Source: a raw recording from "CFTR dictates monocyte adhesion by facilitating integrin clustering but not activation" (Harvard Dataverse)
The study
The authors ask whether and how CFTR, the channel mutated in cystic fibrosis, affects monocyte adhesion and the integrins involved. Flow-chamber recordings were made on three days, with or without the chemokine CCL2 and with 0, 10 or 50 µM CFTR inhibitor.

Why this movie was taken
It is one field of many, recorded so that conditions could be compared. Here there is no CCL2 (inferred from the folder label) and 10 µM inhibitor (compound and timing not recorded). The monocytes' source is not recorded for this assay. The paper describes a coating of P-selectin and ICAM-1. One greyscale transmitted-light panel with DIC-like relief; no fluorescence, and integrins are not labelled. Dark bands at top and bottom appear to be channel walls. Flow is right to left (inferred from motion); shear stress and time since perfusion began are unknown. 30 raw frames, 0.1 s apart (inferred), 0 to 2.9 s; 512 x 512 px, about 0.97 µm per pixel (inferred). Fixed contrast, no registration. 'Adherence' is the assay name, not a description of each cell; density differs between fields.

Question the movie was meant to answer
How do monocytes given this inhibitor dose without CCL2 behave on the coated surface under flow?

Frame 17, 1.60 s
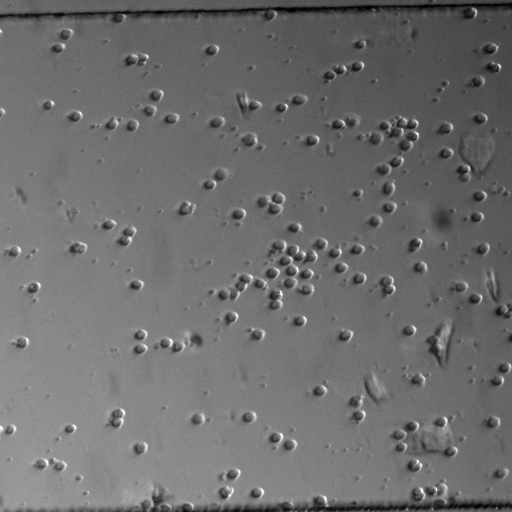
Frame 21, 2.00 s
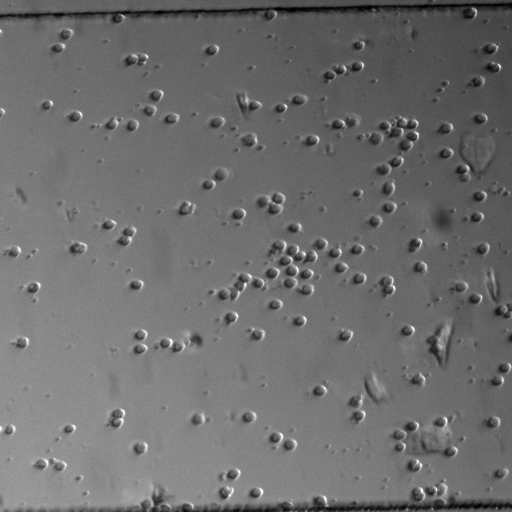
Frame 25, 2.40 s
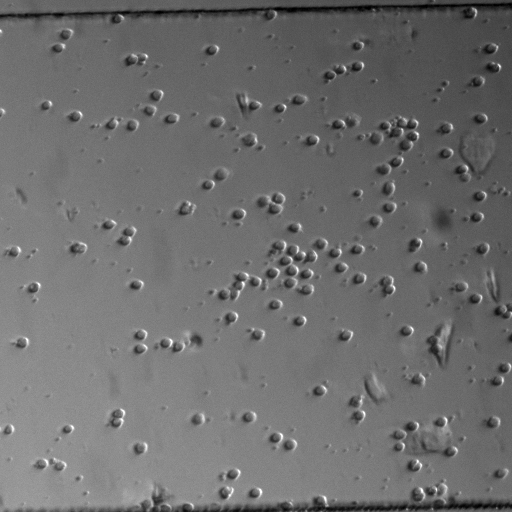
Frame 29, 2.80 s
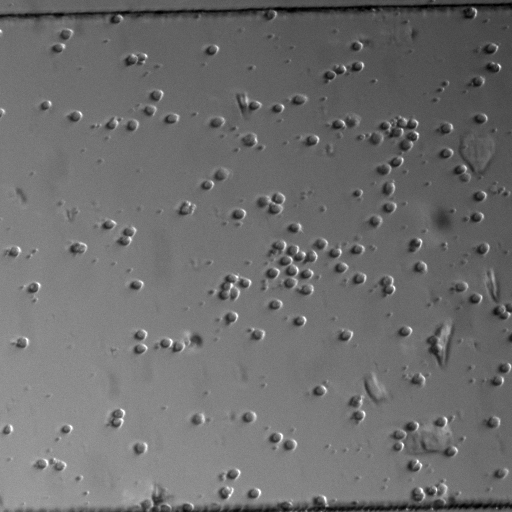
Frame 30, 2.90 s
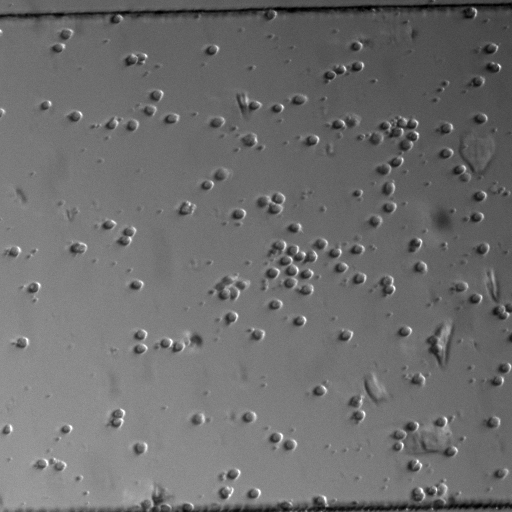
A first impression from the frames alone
Three monocytes stop and go in step, although the trailing one has no clear contact. All three cells blur at 2.70 s, are sharp at 2.80 s and blur again at 2.90 s, while the held pair beside them stays sharp. Obstruction by the pair explains the leading cell, but less easily the trailing cell, which starts and brakes within the same 0.1 s. The trio may therefore be joined by cell-cell bonds or thin membrane tethers below resolution, so that they share load and fail together. L-selectin binding PSGL-1 is a known link between leukocytes. Linkage here is inference; a local drag change or simultaneous loss of support could also synchronise them.

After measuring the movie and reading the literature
Three touching monocytes move in step past obstacles
In one clip, three touching monocytes pushed by flow speed up, slow down and slip past two stuck cells almost in step, but the images cannot tell whether they are stuck together or simply queued and pushed from behind.

The key test could not be run: to tell cells that stick together from cells that merely queue, one needs groups pressed against an obstacle without cell-cell adhesion. The other five movies offered one such case, poorly matched (r -0.45). What follows rests on one trio in one movie.

Three monocytes at the downstream edge of a group are carried by flow against two held cells. As the first reader saw, all three smear at 2.70 s, are sharp at 2.80 s and smear again at 2.90 s, while their neighbours stay sharp. A static cell nearby does not move, so drift, focus and splicing are excluded.

Two points need correcting. The cells already move in step earlier: over frames 1-27 their velocities correlate at 0.89-0.96, with spacings varying by 0.19 and 0.28 px. And the trailing cell is not clearly separate: its rim abuts the middle cell's. The stops have a visible cause. The lead pivots on one held cell, slips off, and lies beside the second when the trio pauses.

Being adjacent does not usually produce such motion: 0 of 19 pairs of adjacent movers in five other movies came close (maximum 0.42), and tracking noise is not the reason. Two pairs closing on each other, outside that criterion, reached 0.66 and 0.60. The trailing cell also moved 3.4 px sideways towards the middle cell's line; only 1 of 83 solitary movers shifted more than 2 px that way. Both facts favour adhesion, but neither control had an obstacle in front.

Other measurements speak against a stuck-together unit. In the slow phase the correlations fall to 0.35-0.63, and the trailing cell's sideways steps do not follow the middle cell's (0.14). The trio bends by 15 degrees. Spacings shorten before the slip and recover after it, and the trailing cell leads by about a quarter of a frame. Those are signs of pushing, not of links under tension failing together.

I therefore put weak mutual adhesion at about 50% and a bond-free queue at about 42%. Seen: in-step motion, contact, obstruction. Untested: bonds, tethers, molecules, load sharing and any effect of CFTR inhibition.

The nearest paper opened, PMC5437312, shows L-selectin-PSGL-1 links between flowing neutrophils; PMC4928115 shows load-release microjumps of single cells. What remains new is one example, not a mechanism. The source paper's text was not available. Fast membrane-dye imaging of obstructed groups, with and without selectin blockade, would decide.

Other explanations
(1) Compressed queue without bonds (about 42%): flow presses the rear cells on the obstructed lead and all advance as it slips. FOR: contact throughout; compression before and re-expansion after the slip (9.3 and 14.1 px in frame 29); trailing cell leading by about 25 ms (interval -0.40 to -0.15 frame with assumed 0.07 px noise; measured static noise is 0.017 px, but moving cells may be worse); lead beside held cells at both pauses. AGAINST: cross-flow shift of the trailing cell, though flow deflected round the obstacle could cause it; near-fixed spacing. 
(2) Shared local drag change (about 5%): AGAINST, other movers in the field do not step with the trio (maximum r 0.14); flow very close to the trio was not measured. 
(3) Independent bonds failing together by chance (about 2%): AGAINST, two separate matched fast episodes before the final slip. 
(4) Camera, drift, focus or splice (<1%): a nearby static cell is motionless and sharp. 
(5) Long invisible tethers between cells: not needed, since rims touch; not excluded.

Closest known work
Nearest opened: PMC5437312. Same: leukocytes linked through L-selectin-PSGL-1 under flow, in antibody-blockable aggregates that persist across the field, and secondary interactions with neutrophils rolling on P- or E-selectin. Differs: mouse neutrophils, mutant L-selectin, wild-type cells did not form such aggregates; the passages read show no stop-and-go past held cells. 
PMC4928115 (passages opened): load-bearing tethers break with a forward microjump on P-selectin; single neutrophils, cell-to-surface tethers. 
PMC3392659 (passages opened): L-selectin in secondary capture; no group motion in the passages. 
PMC8230032 (passages opened): tether mechanics; nothing on linked neighbours in the passages. 
PMC13685610 (passages opened): integrin clustering; no group motion in the passages. 
PMC3656870 (abstract only): monocyte tethers to VCAM-1. 
Left as new: one example of a touching monocyte trio slipping past two held cells in step; no new mechanism.

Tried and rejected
COULD PROCESSING HAVE PRODUCED IT? Raw frames were used, without registration, for all tracks. Tracking noise on static cells is 0.011-0.031 px per frame, far below the trio's 0.1-1.5 px steps. Adaptive templates on touching cells could share edges and so inflate correlation or stabilise spacing; the 19 control pairs were tracked in the same way and did not show it, and frame 29 independently shows the joint displacement. Averaging could mislead only on contact; single-frame profiles agree. Excerpting matters: the trio was picked because it looked synchronised, and the clip ends in mid-slip. 
A shifted-copy fit of frame 28 left residuals of 0.42-0.56 and was dropped. A projection gave 33%, 43% and 44% of the change completed for lead, middle and trailing cells; overlaps make it rough. The first tracking run returned nothing. Beads left upstream of the trailing cell may be tether anchors or uncovered particles; untested. No dose effect was tested.

